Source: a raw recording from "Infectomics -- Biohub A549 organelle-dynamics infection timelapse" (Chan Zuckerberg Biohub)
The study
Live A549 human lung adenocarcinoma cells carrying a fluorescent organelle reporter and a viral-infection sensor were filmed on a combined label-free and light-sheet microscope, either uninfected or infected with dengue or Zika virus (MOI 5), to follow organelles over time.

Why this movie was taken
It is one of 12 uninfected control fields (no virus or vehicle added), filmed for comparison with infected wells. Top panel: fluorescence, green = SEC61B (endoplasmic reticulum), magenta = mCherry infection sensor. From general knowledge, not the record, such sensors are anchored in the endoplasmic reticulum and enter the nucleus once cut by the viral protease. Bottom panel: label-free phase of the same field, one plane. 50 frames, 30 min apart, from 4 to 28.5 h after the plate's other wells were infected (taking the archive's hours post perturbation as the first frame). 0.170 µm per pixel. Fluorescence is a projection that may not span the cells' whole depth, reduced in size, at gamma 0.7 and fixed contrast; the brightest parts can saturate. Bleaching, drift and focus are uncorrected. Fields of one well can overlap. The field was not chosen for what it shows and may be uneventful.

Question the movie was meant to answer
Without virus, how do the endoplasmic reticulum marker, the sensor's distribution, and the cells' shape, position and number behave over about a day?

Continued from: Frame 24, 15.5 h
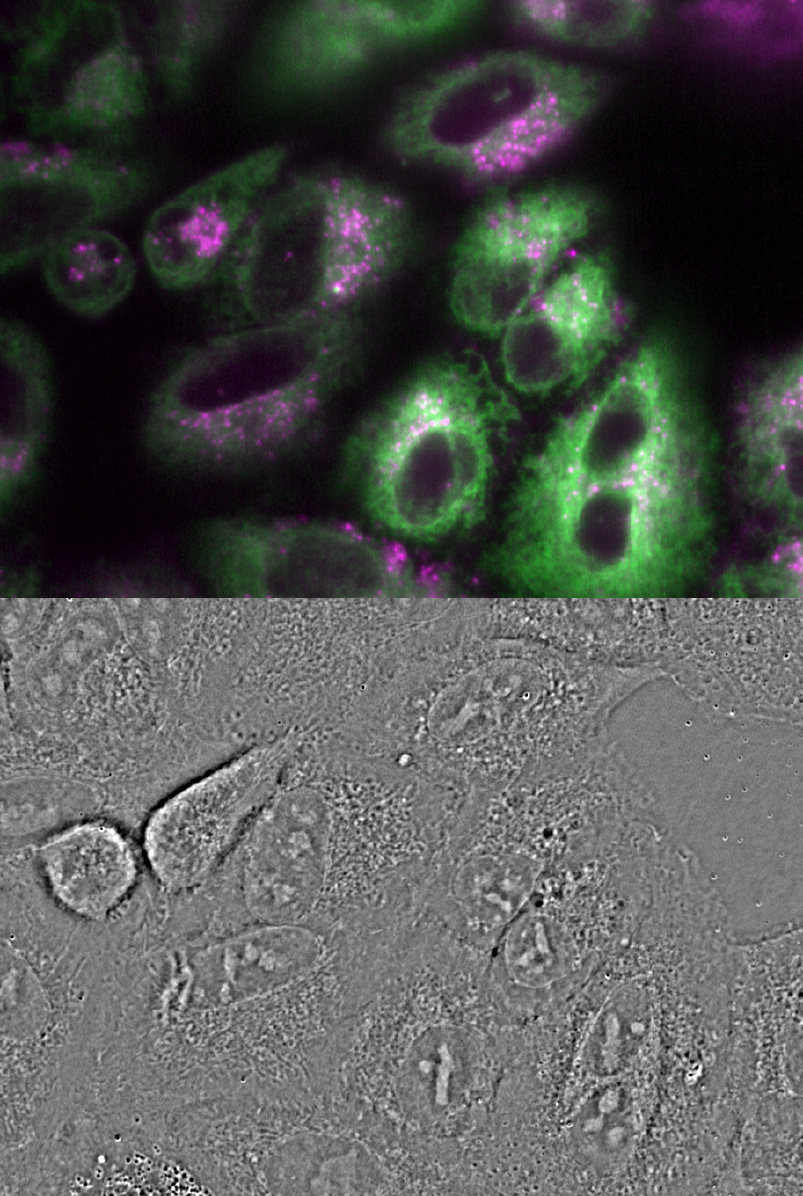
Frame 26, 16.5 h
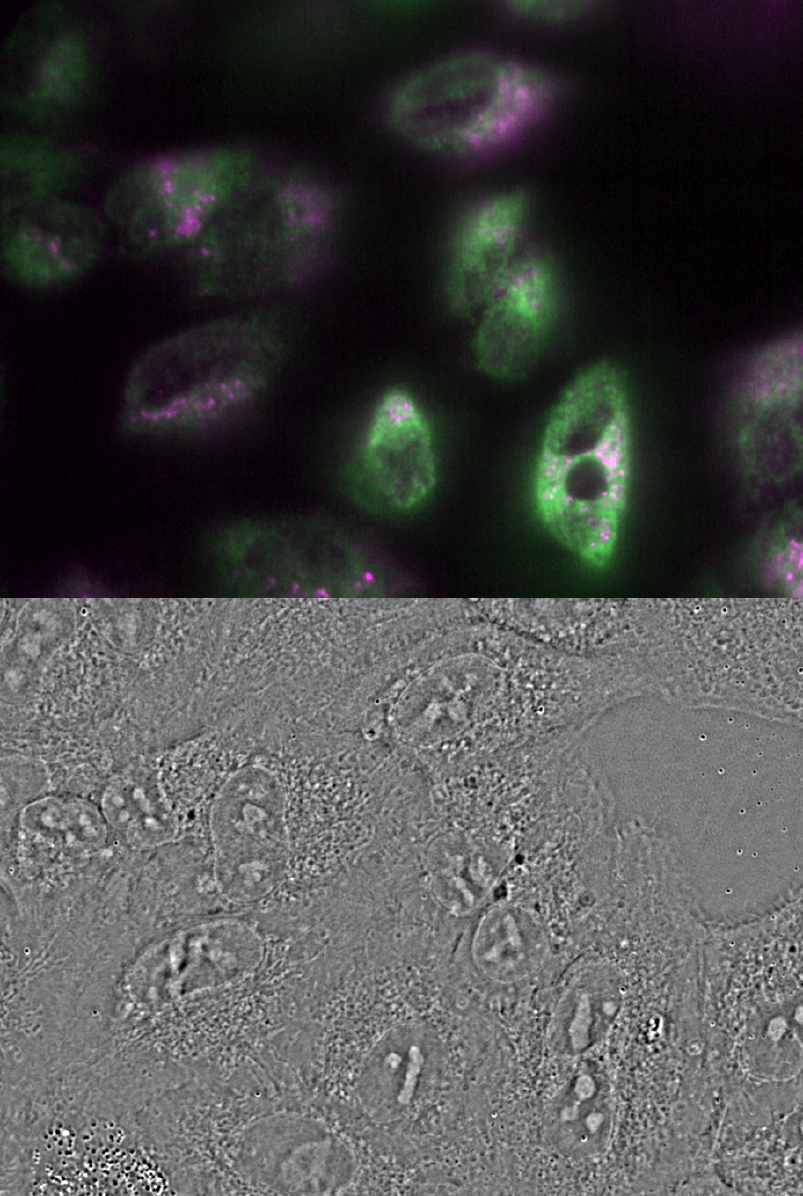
The contracted pair left of centre has now respread, confirming that it was a division: this baseline has gained another cell. Most of the flattening falls in the first half hour, when one daughter lowers its bright phase border and the other still keeps part of it. By 16.5 h both show nuclear outlines and nucleoli, so they have re-entered interphase, each with inherited sensor puncta.

The other cells probably kept their ER spread. SEC61B withdraws to caps and mottled nuclear roofs only by 16.5 h while phase bodies stay flat, again fitting a higher optical section. That section helps with the paired nuclei: one smooth SEC61B-filled dome encloses both, strengthening the binucleate reading, and its height explains why their interiors stay dark while neighbouring nuclei show only their roofs.

The neighbour's crescent is already indistinct by 16.0 h, so a sloping nuclear shoulder again rivals a lasting fold. No nucleus fills with mCherry, and the gap barely changes.

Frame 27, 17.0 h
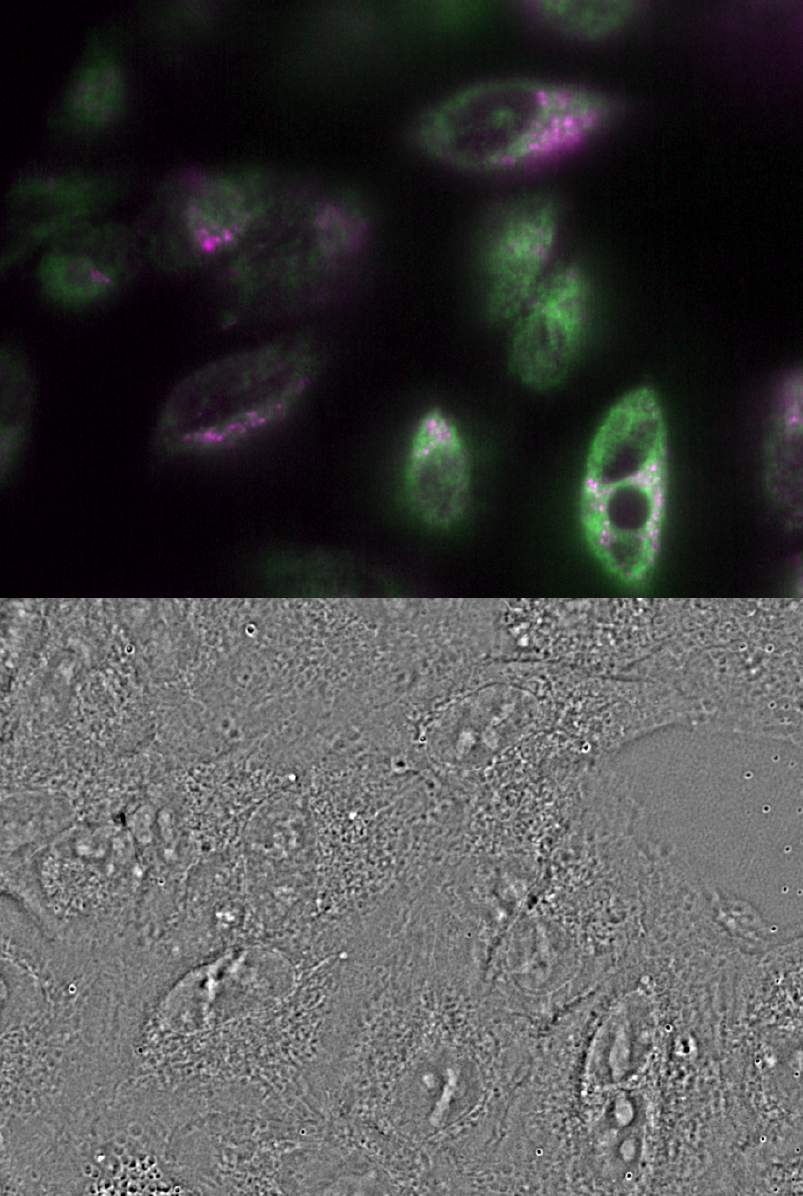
The uninfected cells mostly hold their state through this half hour. Nearly all bodies shift together relative to the field, so this is stage drift rather than coordinated migration, and no new division or death is evident.

The recently divided edge daughters remain separate and in interphase, with a narrow SEC61B-poor cleft between them. On the lower daughter's nuclear roof, SEC61B now forms streaks beside dark grooves, probably ER and wrinkled envelope over a nucleus still spreading. Their sensor puncta are less visible, more likely because they lie below the section than because they were degraded.

In the tall paired-nucleus cell, one ER dome still surrounds two dark areas. The lower is strikingly circular and smaller than the nuclear outline in phase, so my reading of both as nuclear interiors is less secure: it may be a nuclear summit or an overlying vacuole.

A small folded sheet appears at the gap's lower-left border, consistent with renewed ruffling. Sensor puncta remain juxtanuclear, and no nucleus fills with mCherry.

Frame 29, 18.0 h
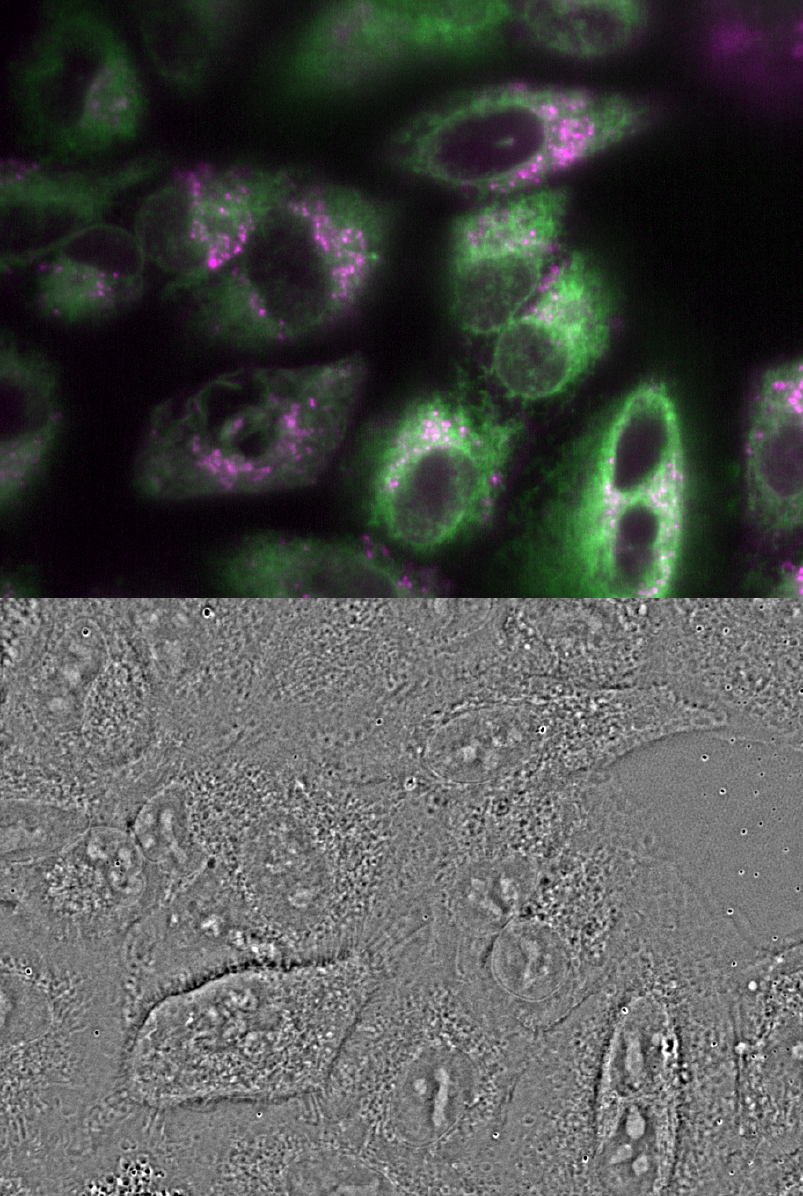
The lower-left cell has most likely entered mitosis, the fourth such entry in this baseline. At 17.5 h it was still spread, with a smooth dark oval nucleus; by 18.0 h its edges have drawn in to a sharply bordered polygon with thin projections, probably retraction fibres. The intact nuclear outline is gone. SEC61B forms curved strands, probably ER cisternae, around an irregular dark ring with signal at its centre. This would fit prometaphase chromosomes arranged around the forming spindle, although contraction from stress is not excluded until it divides. Sensor puncta have spread from their one-sided band to surround this region, as happens when interphase microtubules are rebuilt into a spindle.

Elsewhere a lower section restores nuclear rims and peripheral ER. The edge daughters' nuclei look smooth, so the earlier grooves were shallow or confined to the roof. The circular void in the paired-nucleus cell now widens into an oval matching the lower nucleus, making a nuclear summit likelier than a vacuole. Interphase nuclei remain free of strong mCherry.

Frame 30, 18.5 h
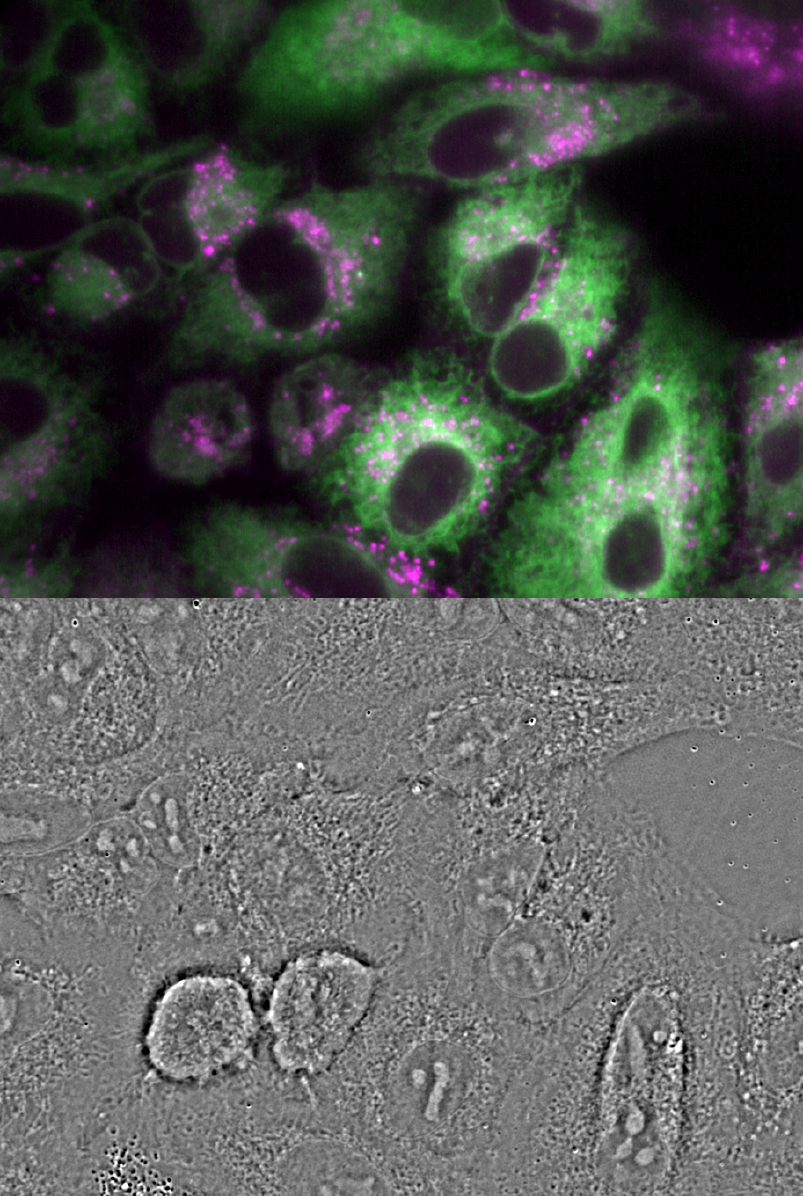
The lower-left cell has divided, which confirms its 18.0 h mitosis and rules out simple stress contraction. Within half an hour it has passed from a probable prometaphase through chromosome separation and cleavage, leaving two rounded, sharply bordered bodies joined or nearly touching across a narrow cleft. Thin projections still reach the substrate and would guide respreading. SEC61B remains patchy around irregular dark areas, and neither daughter has a clear smooth nucleus yet, so envelope rebuilding is probably unfinished. Both inherit sensor puncta, already clustered rather than spread around a spindle.

A lower section now clears the edge daughters' mottled nuclei, supporting nuclear-roof ER. It also shows the paired-nucleus cell's ER spreading broadly beyond its narrow phase outline, with no boundary between the nuclei. That outline is therefore probably a raised ridge over a flat binucleate cell, not its margin. Extra sensor puncta likely come into view with this section, and no nucleus fills with mCherry.

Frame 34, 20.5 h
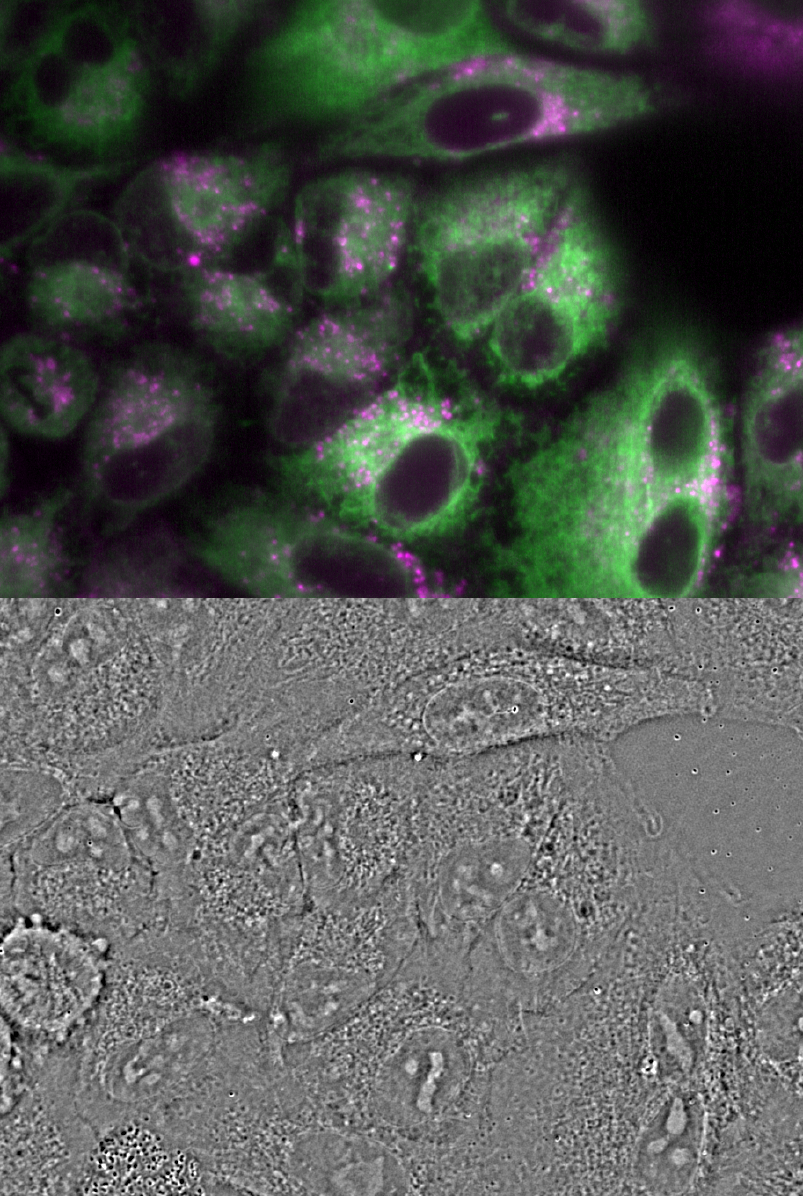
Two more cells bring the baseline to six mitotic entries. The large cell left of the bright edge daughters rounds up by 19.0 h, with SEC61B surrounding an irregular dark area that is probably chromosomes. It has cleaved by 19.5 h, and by 20.5 h both daughters are flat with nucleoli. Their nuclei lie close to the new boundary, while in the right daughter the sensor puncta sit on the far side, as lysosomes drawn to a centrosome left at the old spindle pole probably would.

At the left margin, where no rounded cell was in view at 20.0 h, a blebbing rounded cell holds a dark bar within SEC61B. A second rounded body is partly in view below, so this is probably a fresh division.

The 18.0 h cell's daughters have also respread and regained nucleoli, with crumpled remnants between them. The bright neighbour's crescent returns at 20.0–20.5 h, consistent with either a sloping nuclear shoulder or a fold intermittently in section. An SEC61B spot inside the upper elongated nucleus is probably an envelope invagination; it has been there in most sections since 12.0 h, and on and off since 5.0 h, so such an inpocketing can last for many hours of interphase. No nucleus fills with mCherry.

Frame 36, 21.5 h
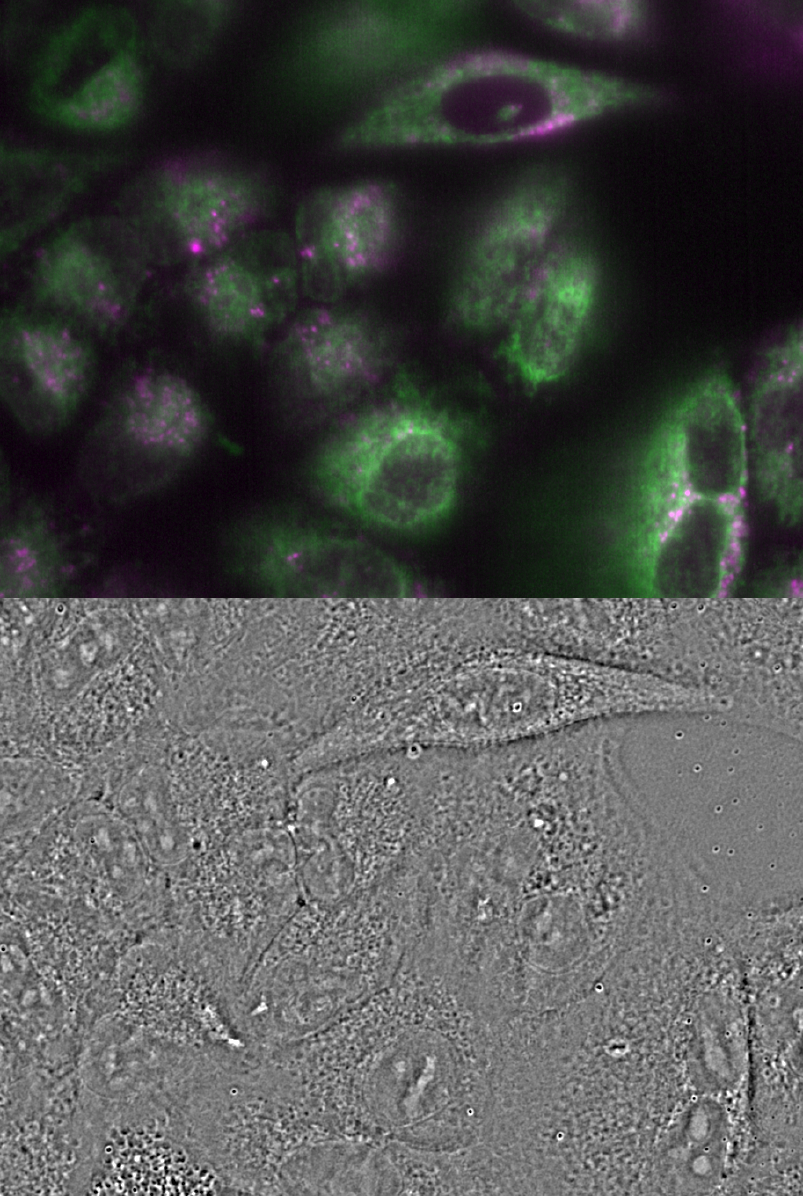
The left-margin cell has now flattened, completing the sixth division. Its blebbing, rounded outline is gone by 21.0 h and nucleoli show nearby by 21.5 h. The dark bar was therefore probably a compact daughter nucleus late in division rather than a metaphase plate.

Elsewhere the optical section rises again, so spread ER drops out while the phase bodies stay broad. In the bright central cell, the SEC61B crescent widens across the nucleus as the section climbs, until mottled ER covers most of it; a sloping nuclear shoulder now fits better than the fold I favoured earlier. The paired nuclei move toward the cell's right-hand neighbour and stay end to end, parted only by a thin ER bridge.

The upper elongated cell narrows and gains a sharper phase border, probably contracting and thickening, and its nucleus stays dark inside while others show only their roofs. The SEC61B spot within it fades, then enlarges, as an invagination from the roof would. No nucleus fills with mCherry.

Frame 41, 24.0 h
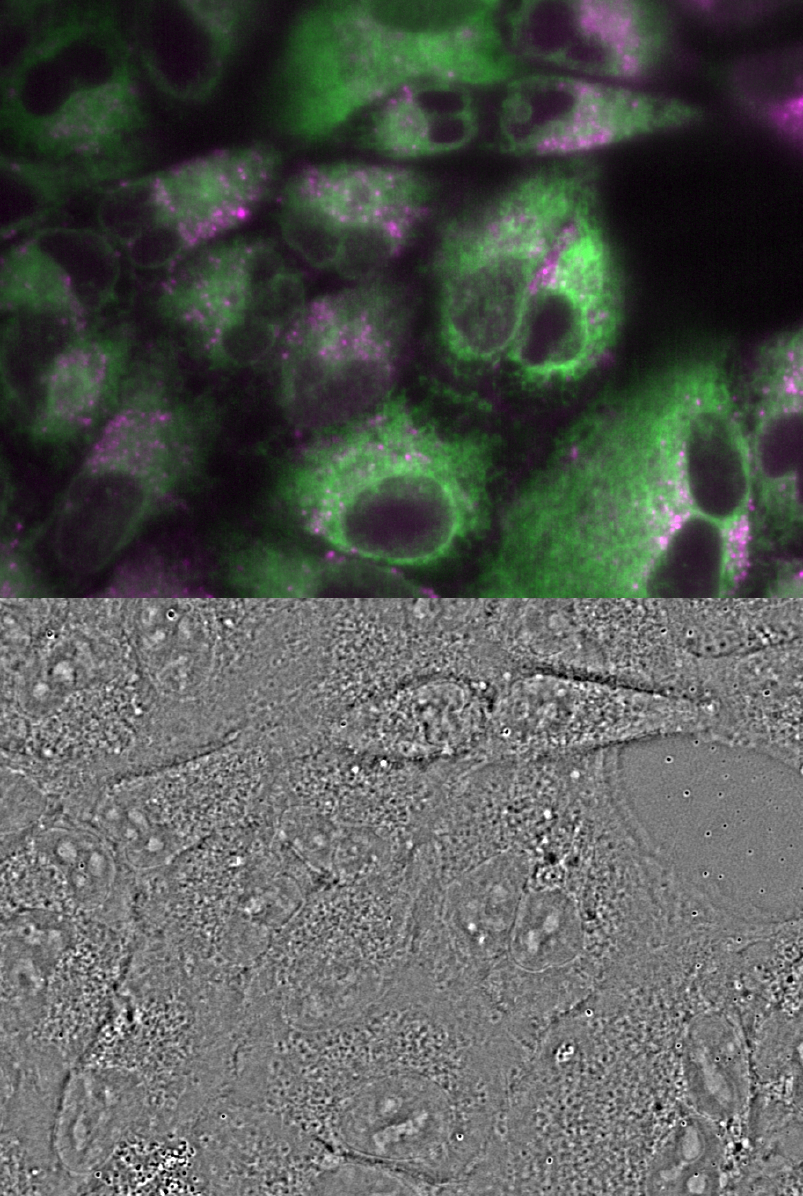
The upper elongated cell has completed the seventh division in this baseline, so its narrowing at 21.5 h was probably early mitotic rounding. By 22.0 h it is swollen and refractile, with SEC61B strands between irregular dark areas that are probably chromosomes. A cleavage furrow pinches it at 22.5 h and two rounded daughters have separated by 23.0 h. They respread more slowly, each still thick at 24.0 h, when a septum divides the left daughter's nuclear region and a small SEC61B ring sits at the edge of the other's. The envelope may have re-formed around incompletely merged chromosome masses, or folded inward as the mother's did before she divided.

Sensor puncta were already biased to one side before the split, and the daughter nearer the gap inherits about 80% of the punctate signal but under 60% of the SEC61B, so sensor load can differ between sisters without infection.

As the section drops sharply at 24.0 h, peripheral ER returns and the bright central nucleus is dark with a complete rim, further favouring the sloping-shoulder reading. The paired nuclei still share broad ER. A large rounded cell partly in view at the upper-right field edge at 22.5 h, flat again by 23.0 h, may also have been mitotic. No nucleus fills with mCherry.

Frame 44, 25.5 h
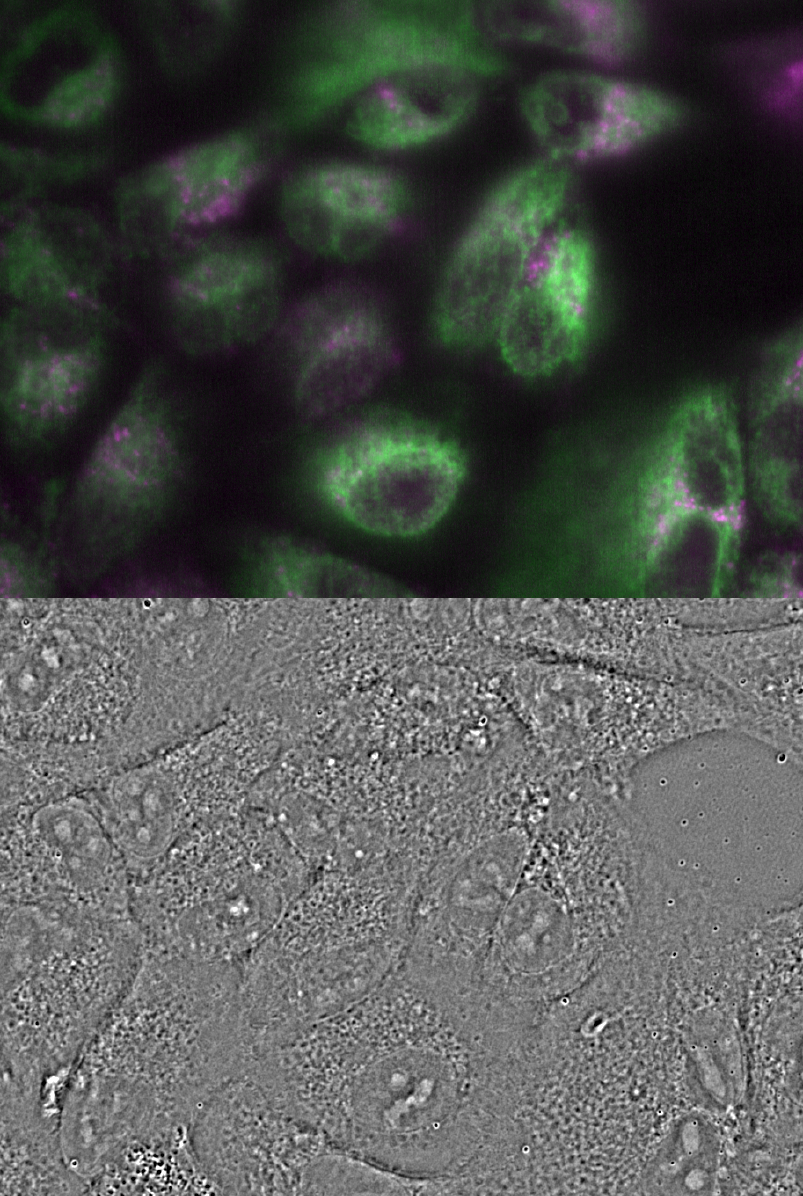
The seventh division's daughters finish returning to interphase, more slowly than the earlier pairs. Their dark phase borders weaken, and nuclear outlines with nucleoli emerge by 25.0 h, about two hours after separation. In the left daughter, the SEC61B septum between nuclear compartments is gone by 24.5 h, leaving one indented nucleus; the lobes probably merged or moved relative to the section. Its sister's small SEC61B ring, about 3 µm across, lies at the nuclear margin at 24.0 h, but by 25.0 h dark nucleus surrounds it within the envelope. An envelope invagination cut crosswise therefore fits better than a separate micronucleus.

A low section until 25.0 h resolves tubular, branching peripheral ER in the bright central cell and edge pair. By 25.5 h it has risen to nuclear roofs, so this ER loss is optical; phase bodies stay spread.

In the right edge daughter, sensor puncta stay in a compact band by its sister's border. Coarse phase granules lie there, and they include dark, fluid-like vesicles as well as dense ones, which favours lysosomes and late endosomes but does not exclude aggregates. No nucleus fills with mCherry, no new division is clear, and the gap barely changes.

